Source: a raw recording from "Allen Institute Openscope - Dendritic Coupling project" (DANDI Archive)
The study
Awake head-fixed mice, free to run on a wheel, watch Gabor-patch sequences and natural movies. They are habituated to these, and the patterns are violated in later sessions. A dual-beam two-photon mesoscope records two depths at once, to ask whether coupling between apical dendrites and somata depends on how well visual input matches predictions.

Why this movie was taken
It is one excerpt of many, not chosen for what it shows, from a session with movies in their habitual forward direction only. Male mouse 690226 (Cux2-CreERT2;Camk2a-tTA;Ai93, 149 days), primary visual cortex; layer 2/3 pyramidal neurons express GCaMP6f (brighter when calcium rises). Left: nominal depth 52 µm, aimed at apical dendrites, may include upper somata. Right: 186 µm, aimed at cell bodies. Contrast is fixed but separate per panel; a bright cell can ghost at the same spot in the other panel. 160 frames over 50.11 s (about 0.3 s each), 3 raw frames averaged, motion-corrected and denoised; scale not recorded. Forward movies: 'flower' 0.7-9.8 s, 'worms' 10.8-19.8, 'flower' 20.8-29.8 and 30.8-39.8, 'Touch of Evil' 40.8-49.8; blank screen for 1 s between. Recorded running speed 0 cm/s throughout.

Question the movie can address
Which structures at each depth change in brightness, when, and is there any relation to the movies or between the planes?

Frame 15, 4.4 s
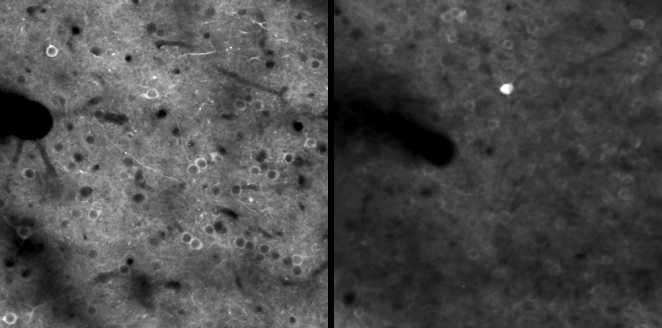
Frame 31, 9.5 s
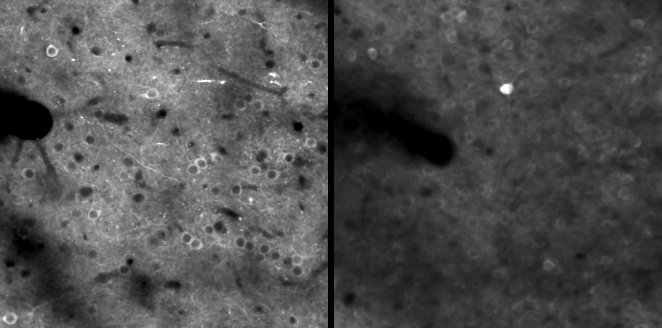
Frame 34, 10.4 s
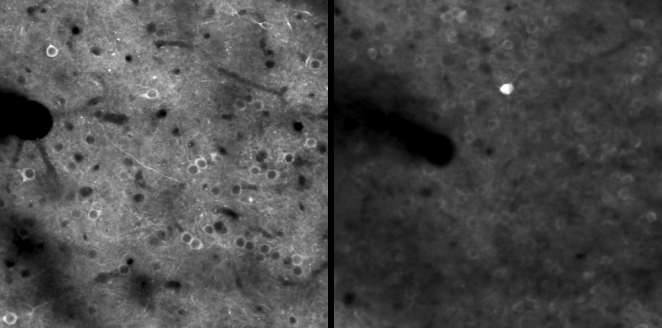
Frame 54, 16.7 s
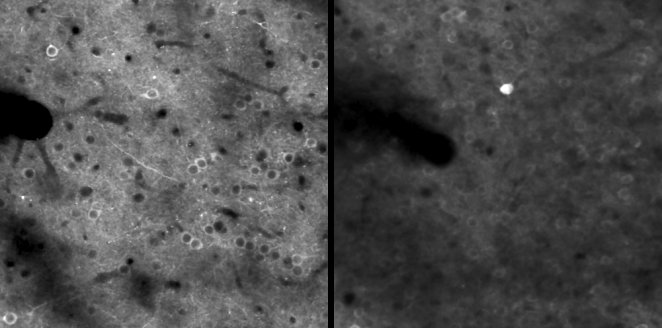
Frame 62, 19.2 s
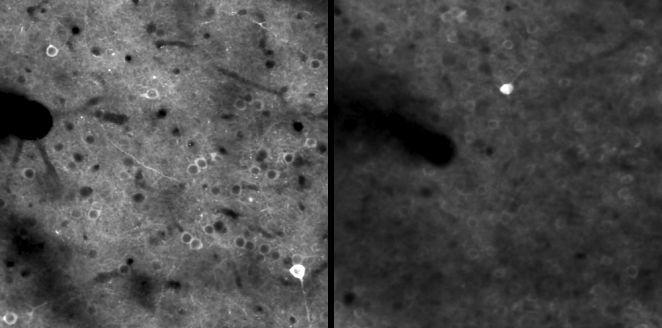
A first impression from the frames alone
The 'lone' upper branch of the fork seems to have its own distant partners, so the fork may be two dendritic sets. Seen: when the upper branch is lit without its sisters (4.1-4.4, 24.3-24.9 s), two short segments some distance away also look lit, and they are lit again at 25.5 s. The sister branches instead join together with a different segment near a small vessel (25.5, 35.6-35.9 s). Inference: there may be two groups. One is the upper branch with far segments, active in all three 'flowers'; the other is the sisters with the vessel segment and the deep soma, active in two. This could be two crossing neurons with staggered visual responses, or two subtrees of one tuft. It weakens the notes' reading of an event restricted to one branch, because the first group is not a single branch.

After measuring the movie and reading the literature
Apparent dendrite fork behaves as two groups
What looks like one forked nerve-cell branch, with one arm lighting up alone, behaves as two sets of dendrite pieces that brighten on different schedules; they may belong to two overlapping neurons, but that was not tested.

First, what could not be done: the junction cannot be traced in depth and the full session was not available, so whether the fork is one neuron or two is untested. A group-2 event without group 1, which would favour two cells, was sought and not found (0 of 2).

What is seen is that the lone upper arm is not alone. It shares its time course with three far segments and a dot (r 0.91-0.98), while the two other arms share theirs with a segment beside a vessel (0.95-0.98). The first group is lit with little or no second-group signal in 3 of 3 'flower' showings; the second joins in 2 of 3. The strongest test is 'flower' 3, not used to outline the far segments: the arm brightens at 34.4-35.0 s, dips at 35.3 s and rises again, and each far segment does the same; the sisters join only the second rise. Drift, repeats and saturation do not explain it. Averaging to 0.3 s hides the order within a rise.

Magnified, the sisters form one bent line below the upper arm, separated by a gap, meeting it only at about (168,65). When the first group is active alone, signal is strong to that point and falls sharply beyond it. A diffuse glow follows the first group, and a deep soma at (198,90) follows the second at 0.94, the best of 93 deep spots (next 0.72), on two events. I infer two overlapping neurons, about 70%.

Against this: the arm ends exactly on the sister dendrite; the first group is active in both sister events; the left sister shows a weak rise (up to 10%) in 'flower' 2 before the main event; the soma has two small events that its supposed dendrites do not follow; and in quiet periods the groups are not separable. Two subtrees of one tuft therefore remain at about 27%. Correlation alone is also not proof of one cell: a dendrite about 145 px away reaches 0.76-0.79 with the arm.

The earlier clip of the same area does not contain the fork, so nothing here generalises beyond this one fork. The hazard is known: Kerlin and colleagues excluded crossing axons and boutons that would mimic independent dendrite activity (PMC6821494), and the OpenScope group allows discontinuous segments to form one unit (PMC10192216). No paper on this dandiset was found. The result is a useful local correction, 'one branch alone' becomes 'one group ahead of another', not a new phenomenon.

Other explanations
(a) Two subtrees of one tuft with a branch point at about (168,65): about 27%. For: U stops at S1; group 1 active in 2 of 2 group-2 events; weak S1 signal in flower 2; bAP calcium can fail in particular branches (PMC8979587). Against: sharp drop at the junction, separate glow, soma flat in 3 of 3 U-alone epochs, independent events reported rare in L2/3 dendrites (PMC6821494).
(b) Event confined to one branch: about 2%. F1-F3 and the dot follow U, including in held-out flower 3.
(c) Artefact: about 1%. Stable registration; different dynamics in one field; dendritic shapes. Three-frame averaging (0.3 s) hides the order within a rise, and denoising may smooth or share signal, but neither would readily give separated segments the same dip while nearby S1-S2 stays dark. Excerpting leaves only 3 flower showings and 2 group-2 events.
(d) Group 1 is itself several cells locked to the same movie moment: not exclusive of the above. An unrelated dendrite about 145 px away, (66,110), reaches r 0.76-0.79 with U, and soma (23,230) and spot (81,171) are also active in all three U-alone epochs. F1, F3 and dot (0.96-0.98) exceed that clearly; F2 (0.80-0.97 by flower, with extra small events) less so.

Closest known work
Nearest, opened: PMC6821494: L2/3 and L5 dendrites imaged with soma or trunk; independent branch events rarer in L2/3 dendrites than in L5 tufts; crossing axons and boutons would otherwise look like strongly independent dendrite activity. Same: the overlap hazard. Differs: high-resolution targeted single cells, motor cortex.
PMC10192216 (opened): same line and consortium; EXTRACT 'dendrite-aware' allows discontinuous segments in one ROI; suggests merging above r 0.8. Same: separated segments as one unit. Differs: method, no fork case.
PMC10860604 (opened): same extraction approach.
PMC12121936 (opened): correlation clustering of ROIs of one cell; shown on CA1 axons.
PMC8979587 (opened): bAP calcium fails in some L2/3 branches while sisters respond; makes the one-cell rival conceivable.
PMC6974354 (abstract only): L5 V1 tuft events mostly tuft-wide.
Left as new: only this instance and its regrouping.

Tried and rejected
Deep soma for group 1: best r 0.82 beside the large vessel; (116,134) does not follow the U-alone epoch of flower 3; (249,76) absent in flower 1. Earlier session: plane not matched. Group-2-only event: small isolated peaks of S2 (7%, 29.0 s) and V (10%, 46.3 s) occur without U, but the other group-2 pieces do not share them, so they do not count. Coincidence in flower 3 as proof of one cell: weak, since other cells peak nearby in time, e.g. (183,66); but the frame-wise blob count showed no crowd at frames 114-115 (4 and 2 blobs), which does not support a general burst there. Segment clustering across movies is coarse (12-17 segments).

